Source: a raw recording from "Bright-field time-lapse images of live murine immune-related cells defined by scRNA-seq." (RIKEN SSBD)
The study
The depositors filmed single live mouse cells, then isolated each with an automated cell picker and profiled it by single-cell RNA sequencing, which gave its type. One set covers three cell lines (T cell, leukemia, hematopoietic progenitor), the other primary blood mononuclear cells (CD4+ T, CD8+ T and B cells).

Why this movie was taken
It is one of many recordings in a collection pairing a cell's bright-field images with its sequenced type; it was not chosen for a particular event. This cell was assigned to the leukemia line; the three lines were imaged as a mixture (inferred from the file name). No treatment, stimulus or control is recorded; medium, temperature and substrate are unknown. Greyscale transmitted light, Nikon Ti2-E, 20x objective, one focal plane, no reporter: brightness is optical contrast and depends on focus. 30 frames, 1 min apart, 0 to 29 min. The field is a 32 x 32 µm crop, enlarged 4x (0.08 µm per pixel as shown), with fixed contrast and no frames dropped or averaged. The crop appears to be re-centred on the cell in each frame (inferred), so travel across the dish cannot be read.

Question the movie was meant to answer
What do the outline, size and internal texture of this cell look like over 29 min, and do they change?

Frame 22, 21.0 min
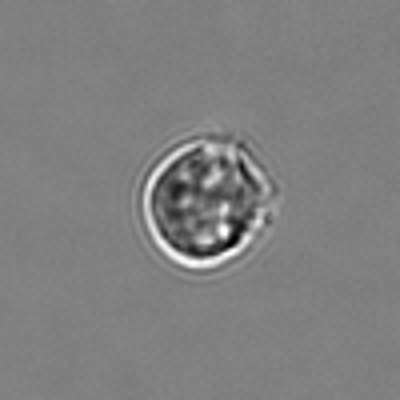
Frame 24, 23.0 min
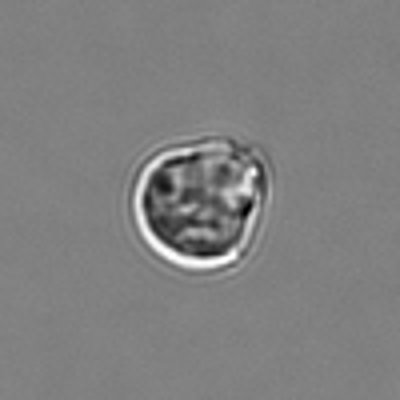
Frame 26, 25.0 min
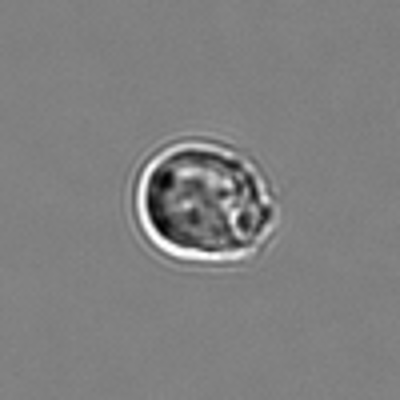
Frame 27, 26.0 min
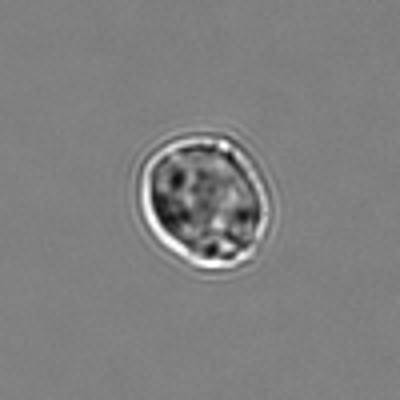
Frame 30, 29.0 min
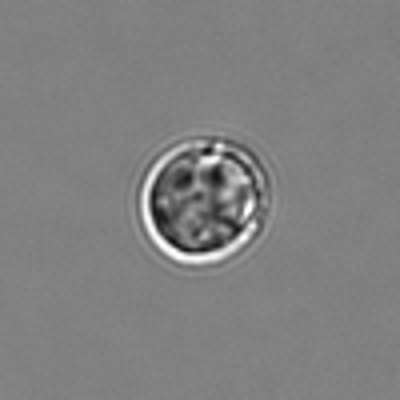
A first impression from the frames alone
A dark-centred, briefly ringed body in the collapsing wedge may be followed inward, as expected of a newly closed macropinosome. Seen: the wedge contains a dark spot with a pale surround at 24 min. A bright-rimmed, dark-centred ring about 2 µm across lies just inside the collapsing corner at 25 min, and a dark spot lies almost there at 26 min. A similar spot is farther along the flank at 27, then nearer the interior at 28 and 29 min, about 4 µm in all by eye. The notes took loss of the ring at 26 min as evidence against a vesicle, but a dark centre is still at that place. Established: collapsing ruffles can seal into macropinosomes, which move inward. Inference: this may be one vesicle's formation and early transport. The 26 to 27 min step of about 2 µm is the weakest link. Folded membrane, a granule or an older dark body returning to focus would look similar.

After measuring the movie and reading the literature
Ringed dark spot cannot be called a macropinosome
In one leukemia cell a small dark spot with a pale ring is really present as a bulge subsides, but one image a minute in one plane cannot show that it is one newly swallowed vesicle moving inward, and similar ringed dark spots occur in this cell before the bulge and in 4 of 5 other movies.

Untested first: identity of the spot between frames, and whether it holds fluid. Neither can be settled from one plane per minute with no tracer. My attempt to trace an older dark body into the wedge came out against a single older body (worst step 3.1 µm).

A cell that folds its surface inward can trap a droplet of fluid, a macropinosome, which then moves toward the cell centre. The first reader suggested this for one leukemia cell as a bulge subsided at 24 to 29 min.

Seen, in 1 event of 1 cell: at 25 min a dark centre (grey 38) lies within an incomplete bright rim (158) about 1.9 µm across, far above noise of about 1.5 levels. A dark spot lies 0.5 µm away at 26 min. Spots at 27, 28 and 29 min can be joined with steps of 2.1, 0.8 and 1.1 µm, though the 28 min spot is weak. Only 1.2 µm of the 4.4 µm net shift is toward the centroid, and a stronger rimmed spot at 26 min is an alternative heir.

Not shown: one object. Comparable chains arise in 11.5% of scrambled trials and start from 17 of 98 deep spots in real windows. A dark body located by eye in 11 of 12 frames of plate10_64 moved at most 1.0 µm per minute.

The ring is not specific. Of 126 deep dark spots in this movie 4 have a comparable ring, 3 of them before this wedge; in five other movies 26 of 845 do, in 4 of 5. So such rings are uncommon, about 3%, and their appearance here at the right minute is mild support for the reader. Against my reading too, the old body's ring at 27 min is shallower than the candidate's. No other movie showed the event by eye (0 of 5). In this focus cells look dark within a bright rim, so a dark-centred body fits something denser than its surroundings better than fluid; that is inference.

The images were not averaged or projected. Enlargement cannot make the spots, but re-centring and sparse sampling could make a false path.

The record has no paper and does not report this. The nearest result I opened, PMC4689489, already shows ruffles becoming phase-bright macropinosomes that move inward, at 10 s intervals.

Verdict: spots confirmed; track possible but not shown; cause undecided. Ordinary dark bodies joined by eye about 55%, a fold about 23%, a macropinosome about 20%. 3D imaging every few seconds with a fluid tracer would decide.

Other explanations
1. New macropinosome from the wedge: about 20% (about 12% that it is also the same object to frame 30). For: place, timing, size near 1.9 µm, no nearby deep spot found in frame 24 (nearest 3.1 µm). Against: no fluid tracer; strict ring in one frame; ambiguous heir; only 1.2 µm net inward; dark centre, whereas phase contrast shows them bright. 2. Folded ruffle seen end-on in frames 25 to 26, with unrelated spots later: about 23%. For: incomplete ring amid ruffle texture. Against: dark spot within 0.5 µm in frame 27. 3. Noise or processing artefact making the spots: about 2%. Averaging and projection were not used; 4x enlargement smooths the ring but cannot create a 120-level contrast. Re-centring, one-minute sampling and a single plane could produce apparent motion and identity. Cell tilting may contribute: the two bodies' separation falls from 7.0 to 2.4 µm, which in-plane rotation alone cannot do.

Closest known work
Nearest: PMC4689489 (opened, passages): phase-contrast time-lapse every 10 s of PDGF-stimulated mouse fibroblasts; ruffles become phase-bright macropinosomes 0.2 to 5 µm wide that move toward the nucleus, while most ruffles dissolve. Same: proposed sequence and size. Different: adherent stimulated cells, six-fold finer sampling. PMC8590015 (opened, passages): new macropinosomes squeezed inward through actin gaps; about 40% in wild type gain endosomal identity; fluorescence. PMC8355319 (opened, passages): 3D lattice light-sheet of ruffle-to-macropinosome formation; with PI3K inhibited, cups collapse back. PMC9630563 (listing only): macropinocytosis in immune cells. Left as new: at most an unstimulated leukemia cell seen without label, not established here.

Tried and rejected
A ring-contrast score mostly ranked compact dark spots and edge shadows; the frame-26 ring scored 76, third in its own frame and outside the overall top 30, but the score is not ring-specific, so the stricter count of a check replaced it. The first scrambled test was too lenient (97.5% at 2.2 µm) and failed its positive control: the long-lasting body was not distinguished from chance (0.14). Texture registration could not remove cell rotation. Linking an older dark body into the wedge failed, so my earlier idea of a single pre-existing body was weakened.

